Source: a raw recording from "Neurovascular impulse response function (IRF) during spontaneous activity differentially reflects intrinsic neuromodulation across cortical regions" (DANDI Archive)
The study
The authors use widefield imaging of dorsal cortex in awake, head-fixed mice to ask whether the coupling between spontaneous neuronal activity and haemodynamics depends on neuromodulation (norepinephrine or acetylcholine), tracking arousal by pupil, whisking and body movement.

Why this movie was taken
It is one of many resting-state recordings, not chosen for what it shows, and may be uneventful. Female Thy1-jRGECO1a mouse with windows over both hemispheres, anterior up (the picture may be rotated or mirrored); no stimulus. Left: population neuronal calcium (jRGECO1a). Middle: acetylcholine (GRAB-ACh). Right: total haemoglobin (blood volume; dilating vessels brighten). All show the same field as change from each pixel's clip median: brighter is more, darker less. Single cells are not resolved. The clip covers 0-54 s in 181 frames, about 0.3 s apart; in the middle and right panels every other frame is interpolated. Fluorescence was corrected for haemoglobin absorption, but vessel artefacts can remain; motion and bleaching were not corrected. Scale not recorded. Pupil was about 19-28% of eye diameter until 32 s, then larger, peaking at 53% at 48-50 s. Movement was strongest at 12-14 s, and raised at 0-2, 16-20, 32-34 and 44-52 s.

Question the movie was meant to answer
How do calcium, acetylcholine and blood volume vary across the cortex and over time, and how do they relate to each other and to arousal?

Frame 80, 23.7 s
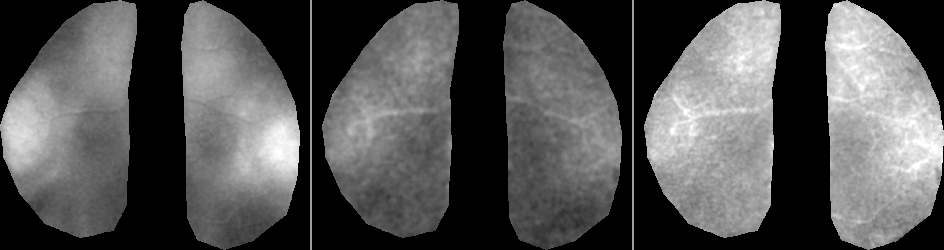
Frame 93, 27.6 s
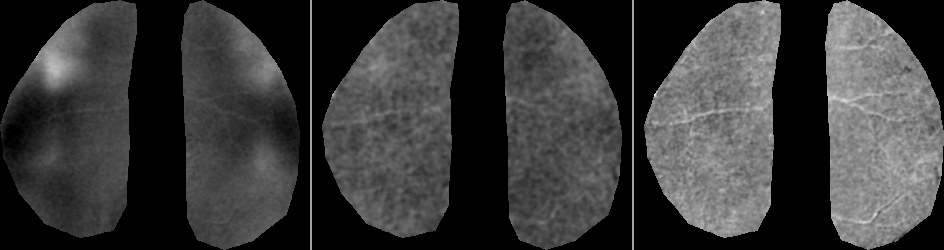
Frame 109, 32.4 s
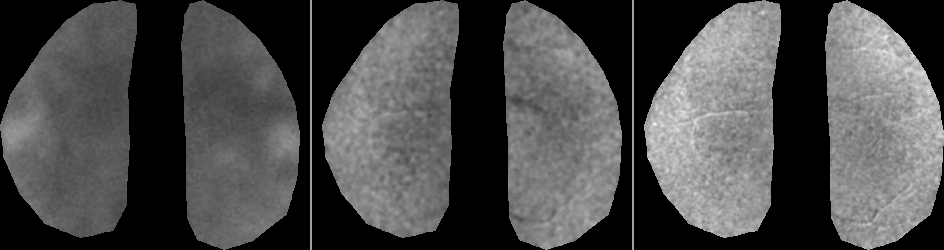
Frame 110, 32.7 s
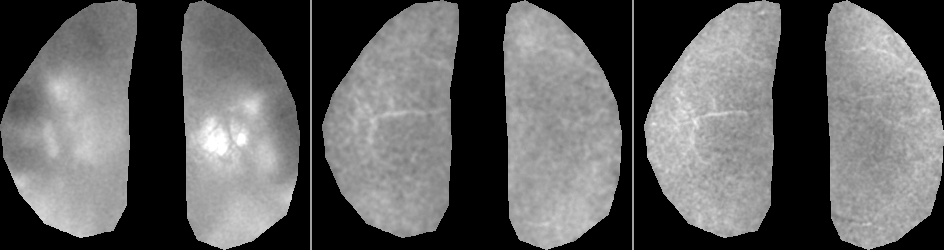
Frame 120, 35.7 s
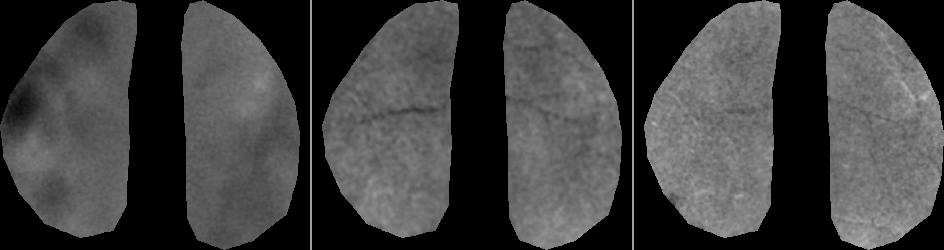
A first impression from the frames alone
Blood volume fills or spares one compartment with the same sharp vascular borders in opposite events. Seen: at 23.7-26.1 s tissue anterior and lateral fills strongly, while a medial block just posterior to the transverse vein stays low, with an abrupt edge along the vein and another near the zigzag vessel. At 46.2-48.9 s the same block fills and the neighbours stay low, with nearly the same edges. Fainter versions appear at 11.7-12.3 s (spared) and 39.9 s (relatively spared from loss). Known: calcium and scattered light normally give smooth borders, and pial arterioles feed patchy domains. Inference: the spatial unit of the spontaneous response may be partly a vascular supply territory rather than the neuronal footprint. A cortical area border (limb against whisker cortex) that happens to lie under the vessels is the main alternative. The notes treat filling as following calcium and do not describe these fixed edges.

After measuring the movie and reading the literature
Blood-volume patch follows calcium, not vessel borders
A patch of one mouse's cortex gained less blood than its neighbours in one spontaneous event and more in another, but away from the vessels no sharp border was detected, one edge moved, and the patch's difference from its neighbours mostly followed earlier nerve-cell calcium.

Not testable here: arterial supply, cortical area borders, NE and vessel displacement. Mechanism is therefore inferred.

During rest, blood volume took two layouts in one hemisphere. At about 23.7-26.1 s anterior and lateral cortex filled while a medial block behind a transverse vein lagged; at 46.2-48.9 s, with movement and pupil dilation, the block filled and its neighbours did not. The reversal is seen: frame 83, block 1.33 against 2.53 and 2.76 uM; frame 157, 1.71 against -0.08 and 0.27 uM.

The sharp, fixed, vascular edge is not. With vessels masked, none of 4 steps (two vessels, two events) exceeded the 95% level from shifted traces, though a 4 px soft edge would be recovered almost fully; the detection level was 9-20% of map range. The late vein step came close, 19th of 21, with an equal fractional step in lagged calcium. The lateral edge moved 13-26 px. The anterior edge did stay near the vein, 4-11 px apart, as the finding says, but calcium crosses in the same band.

In this mouse the block's blood-volume contrast follows lagged calcium: r=0.87 and 0.79 in two movies, above circular-shift levels of 0.32 and 0.25, still 0.60 in this movie without the two named events, with matching sign in 15 of 16 excursions. Best lags are 1.5 and 1.2 s. The vein's brightening and dipping, and the dilating zigzag, add crisp lines that the eye can take for borders.

Several results speak against a purely calcium account. The two calcium maps are not opposite (r=0.13, against -0.50 for blood volume). One gain explains 34% and 23% of the spatial pattern. Steps in the two signals at the vein are uncorrelated. At 11.4-12.3 s the calcium match is weak and baseline-dependent; near frame 121 the block has more calcium without more blood. Early-event calcium and blood-volume edges at the zigzag lie 11 px apart.

Late-event neighbours have raised calcium without more blood; mean HbT is 0.29 against 1.27 uM. Arousal vasoconstriction fits the dandiset abstract but was untested in this ACh-sensor mouse. Limb-area arteries dilating selectively with movement are in print (PMC7556878), as is early loss of blood volume in large veins (PMC11931294).

Averaging could blur a moving edge, and the excerpt's two extremes were chosen by eye, but smoothing of 0.8-1.5 px cannot make the broad transitions. An area border under the vessels remains compatible; a supply territory is not needed, and a weak one is not excluded.

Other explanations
1) Vascular supply territory with fixed borders (about 6-8%). For: zigzag arteriole dilates vividly in E2; anterior edge lies near the vein in both events; HbT pattern incompletely explained by calcium; E2 vein step ranks 19/21. Against: 0 of 4 steps pass the null; lateral edge moves 13-26 px. A vein need not bound arterial supply (inference).
2) Cortical area border near the vessels (about 40%; a form of the favoured account). For: calcium crosses half-height in the same band as HbT in front of the block (E1 y=101-110, E2 102-116) and relates to movement here. Open: no map registration; the movement relation did not hold strongly in the other movie.
3) Visual sharpening by vessel pixels (about 75% as a contributor). For: along the vein HbT peaks at 2.58 against 2.2 in front and 1.9 behind in E1 and dips to 0.27 between 0.8 and 1.5 in E2; no detected step once masked. Dilation, emptying and displacement were not separated.
4) Haemoglobin cross-talk into the corrected calcium (about 10%). Against: calcium leads by 1.2-1.5 s. Not excluded for calcium edges close to vessels.

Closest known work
Nearest: PMC7556878 (passages read): states, citing Gao 2015, that pial arteries in the forelimb/hindlimb area dilate substantially more during locomotion than those just outside. Same: movement-linked vascular response confined to a functional area. Differs: vessel diameters, histological map, no sign-reversing block. Left as new: only the description of one block reversing in one mouse, which adds no principle.
PMC11931294 (passages read): locomotion lowers HbT early in large draining veins before whisker vessels rise. Same: dark large vein with brightening cortex. Differs: midline vein, triggered averages, no tissue edges.
PMC5648115 (passages read): spontaneous calcium and oxyhaemoglobin connectivity maps agree at low frequencies; delay about 0.65 s evoked (0.86 s cited for spontaneous). Same: spatial coupling. Differs: connectivity, not single events.
PMC11177117 (passages read): widefield system for calcium, ACh and HbT. Differs: passages read do not address edges.
PMC8270975 (abstract opening only, not opened): vascular-arbour response timing.

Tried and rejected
Fixed sharp edge: sigmoid widths, local steps with shifted-trace nulls and an injected edge: 0 of 4 pass. Whole-movie step at the vein: 22/25, then 20/25, 15/23 and 10/15 as the mask widened, read as vein flank, though wider masks also lose power. A check's automatic trace in the same-mouse movie followed the wrong vein; redone in checks. Chance agreement of two slow signals: circular shifts. Dependence on the two chosen events: dropping them lowers r from 0.87 to 0.60.
Processing: smoothing (0.8-1.5 px) is too small to make a 20-75 px transition. HbT has every other frame interpolated; checks and the correlations in checks (except the a check lag scan) used non-interpolated HbT frames. Event averaging (9-10 frames) could blur a moving edge. Median subtraction sets the zero level and so the sign of weak events. The two events were picked as the extremes of a 54 s excerpt. Contrast scaling and saturation can make edges look abrupt by eye.

